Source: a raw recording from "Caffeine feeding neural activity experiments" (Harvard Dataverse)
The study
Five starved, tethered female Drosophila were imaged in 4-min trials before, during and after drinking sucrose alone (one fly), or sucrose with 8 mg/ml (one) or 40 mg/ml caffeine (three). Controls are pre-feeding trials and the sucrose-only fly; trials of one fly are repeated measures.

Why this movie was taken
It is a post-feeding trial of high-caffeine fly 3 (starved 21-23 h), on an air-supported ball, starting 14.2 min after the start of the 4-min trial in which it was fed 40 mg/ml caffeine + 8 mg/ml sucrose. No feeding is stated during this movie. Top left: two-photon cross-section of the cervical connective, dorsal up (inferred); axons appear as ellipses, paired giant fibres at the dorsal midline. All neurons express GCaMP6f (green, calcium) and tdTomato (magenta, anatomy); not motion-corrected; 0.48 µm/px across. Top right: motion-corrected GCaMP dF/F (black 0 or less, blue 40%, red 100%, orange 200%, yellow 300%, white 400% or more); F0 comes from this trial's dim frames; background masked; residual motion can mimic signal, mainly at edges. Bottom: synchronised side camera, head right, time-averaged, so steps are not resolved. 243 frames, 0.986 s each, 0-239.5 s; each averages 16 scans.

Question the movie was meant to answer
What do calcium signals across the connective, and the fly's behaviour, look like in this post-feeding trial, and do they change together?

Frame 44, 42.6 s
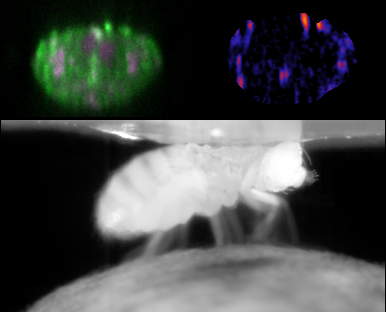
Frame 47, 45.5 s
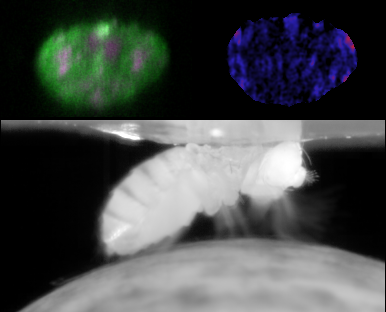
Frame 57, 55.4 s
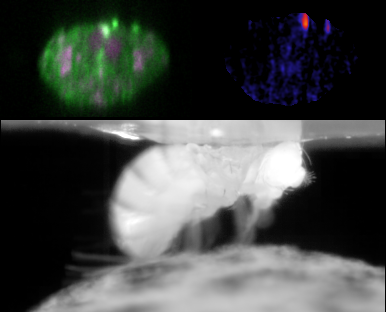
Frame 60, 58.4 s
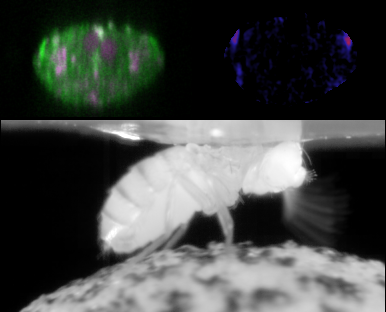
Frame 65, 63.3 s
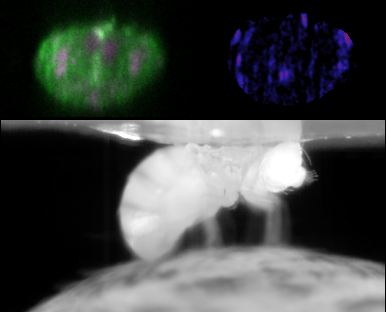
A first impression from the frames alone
The midline-adjacent dorsal profile may be two neighbouring axons, one active in curls and one in pause bursts. Seen: in curled frames (55.4, 68.3, 75.2, 113.8, 122.7 s) one compact profile is hot just beside the bright midline structure. In the bilateral bursts at 40.6 and 184.1 s this region looks split into two slivers. At 47.5 s the hot sliver lies slightly further from the midline than the curl profile, and at 223.7 s the signal forms a broader wedge. At 239.5 s the lateral pair is active with little near the midline. Inference: the notes may pool a curl-linked axon with a pause-burst axon, which would explain why this profile seemed to join unrelated transitions. Two distinct units would tie each more tightly to behaviour. The offset is small and residual tissue motion could produce it.

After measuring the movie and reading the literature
One dorsal spot in fly neck hides separate signals
In three recordings of one fly, what looks like one active spot at the top of the neck nerve contains at least two unrelated signals within about 4 micrometres: a central fibre active while the fly moves, and signal beside it that fires in rare bursts together with spots on both edges.

Not tested, because the data do not allow it: which cells these are, how many, and whether signals ascend or descend. Everything established below comes from three trials of one fly.

The first reader suspected that a hot spot beside the dorsal midline pools two axons. The pixels support at least two sources, but burst signal lies on both sides of the curl profile. Curled frames show one dF/F peak near column 305; frame 187 shows two, at 301 and 309, also visible in raw GCaMP. tdTomato gives the key check: in 15 of 19 bursts paired green peaks straddle one red peak, while in 34 of 36 central-fibre events green sits on red. One-second averaging of moving tissue could double a spot, but should double red too. The raw image is unmasked and not warped by registration, so mask and warping do not explain it either.

Central and outer signals are uncorrelated in all three trials (r=0.01, 0.02, -0.01), while the outer one follows the opposite lateral profile (0.91, 0.85, 0.91). Two trials precede feeding, so caffeine is not needed. Evidence that is less tidy: the inner sliver shares signal with the centre (r=0.48), bursts split into two NMF components, paired spacing varies, the centre correlates with displacement in one pre-feeding trial (-0.44), and 4 of 19 bursts coincide with central activity. Flanking was established in 0 of 3 other flies; one is suggestive.

The behavioural labels hold only partly. The central fibre favours curled frames in this movie (15 of 21 peaks) but extended ones before feeding (9 of 18, against 5 curled). What is constant is movement: 1 of 39 peaks falls in a still frame. Bursts tend to follow stillness (10 of 19 two frames earlier, p=0.004, about 0.04 after correcting for nine lags), but only 8 of 19 coincide with it, none of 4 in one trial, and two occur in moving, curled frames. A pause-to-movement role is not established (p=0.09).

I infer separate neighbouring axons in one dorsal bundle. Two axons, several, or a ring-like neurite around the centre cannot be told apart here. The dorsal moonwalker ascending pair, in the nearest paper opened (PMC6197219), is a lead only.

In the passages read, the source paper analyses whole-connective and large-region signals and does not separate these profiles; figures could not be viewed. That connective axons encode different behaviours is expected from population imaging. What remains new is this arrangement in one fly, and a practical warning: a single region of interest here mixes unrelated signals.

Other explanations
1. Tissue motion or averaging doubles one spot (about 4%). For: each frame averages 16 scans, the outer sliver lies at the mask edge, spacing varies, and C correlates with displacement in other4 (-0.44). Against: red stays single while green doubles, raw and motion-corrected images agree, and main displacement correlations are small.
2. dF/F baseline artefact or clipping (about 2%). Against: twin spots in raw green, registered profile peaks of 212 and 179, below the 255 ceiling; same centre bright in other frames. The saturated pixels were not mapped.
3. Flanking signal is one ring-like neurite or several axons, not two (about 35%; sub-case of the main reading). For: A1-A2 partial r 0.69-0.81, ring-like frames, bursts split into two NMF parts. Not resolvable.
4. C is itself two axons, for curled and extended posture (about 25%). For: curl peaks 0.1-0.6 px to one side of red and most extension peaks 0-0.5 px to the other in two trials. Against: not consistent in other5.
5. Bursts are the dMAN pair (about 10%, lead only). For: dorsal, bilateral, correlated. Against: more profiles than one pair; leg push-down not scorable here.

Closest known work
PMC6197219 (opened, relevant sections; nearest): coronal connective imaging with dorsal bilateral dMAN axons (left-right r=0.96) active in all-leg push-downs, and MDNs (r=0.93) before backward walking. Same: sparse, bilateral axon transients in this section. Differs: known sparse lines, no adjacent unrelated units in one profile.
PMC9605690 (opened, passages): nearly 100 descending neurons per fly; about 60% encode walking, very few resting. Same: mixed encoding in the connective. Differs: descending neurons only; this pairing not found in the passages read.
PMC9411199 (opened, parts): same preparation, axons as ellipses, walking-linked fluctuations; no profile-level split.
PMC10076225 (not opened; abstract): ascending neurons encode behavioural state.
What is left as new: this particular arrangement, in one fly.

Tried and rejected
Early peak extraction used a wrong column range and was corrected before use. Motion doubling: tested with tdTomato, disfavoured. Baseline artefact: tested in raw green, disfavoured. C as a pure curl signal: rejected by the pre-feeding trials. Bursts as strict pause signals: rejected (8 of 19 still at peak, 0 of 4 in other4). Pause-to-movement role: not established (p=0.09). Caffeine as a requirement: rejected for this fly. Generality across flies: not established (0 of 3).
Limits: stillness is ball-texture sharpness above each movie's 75th percentile, and some frames that look still narrowly miss it (other4 frame 43); walking direction was not measured; event thresholds were chosen by eye and give 18 or 21 main C peaks; C peaks for the red-alignment test were chosen for low burst signal; trials are repeated measures of one animal.

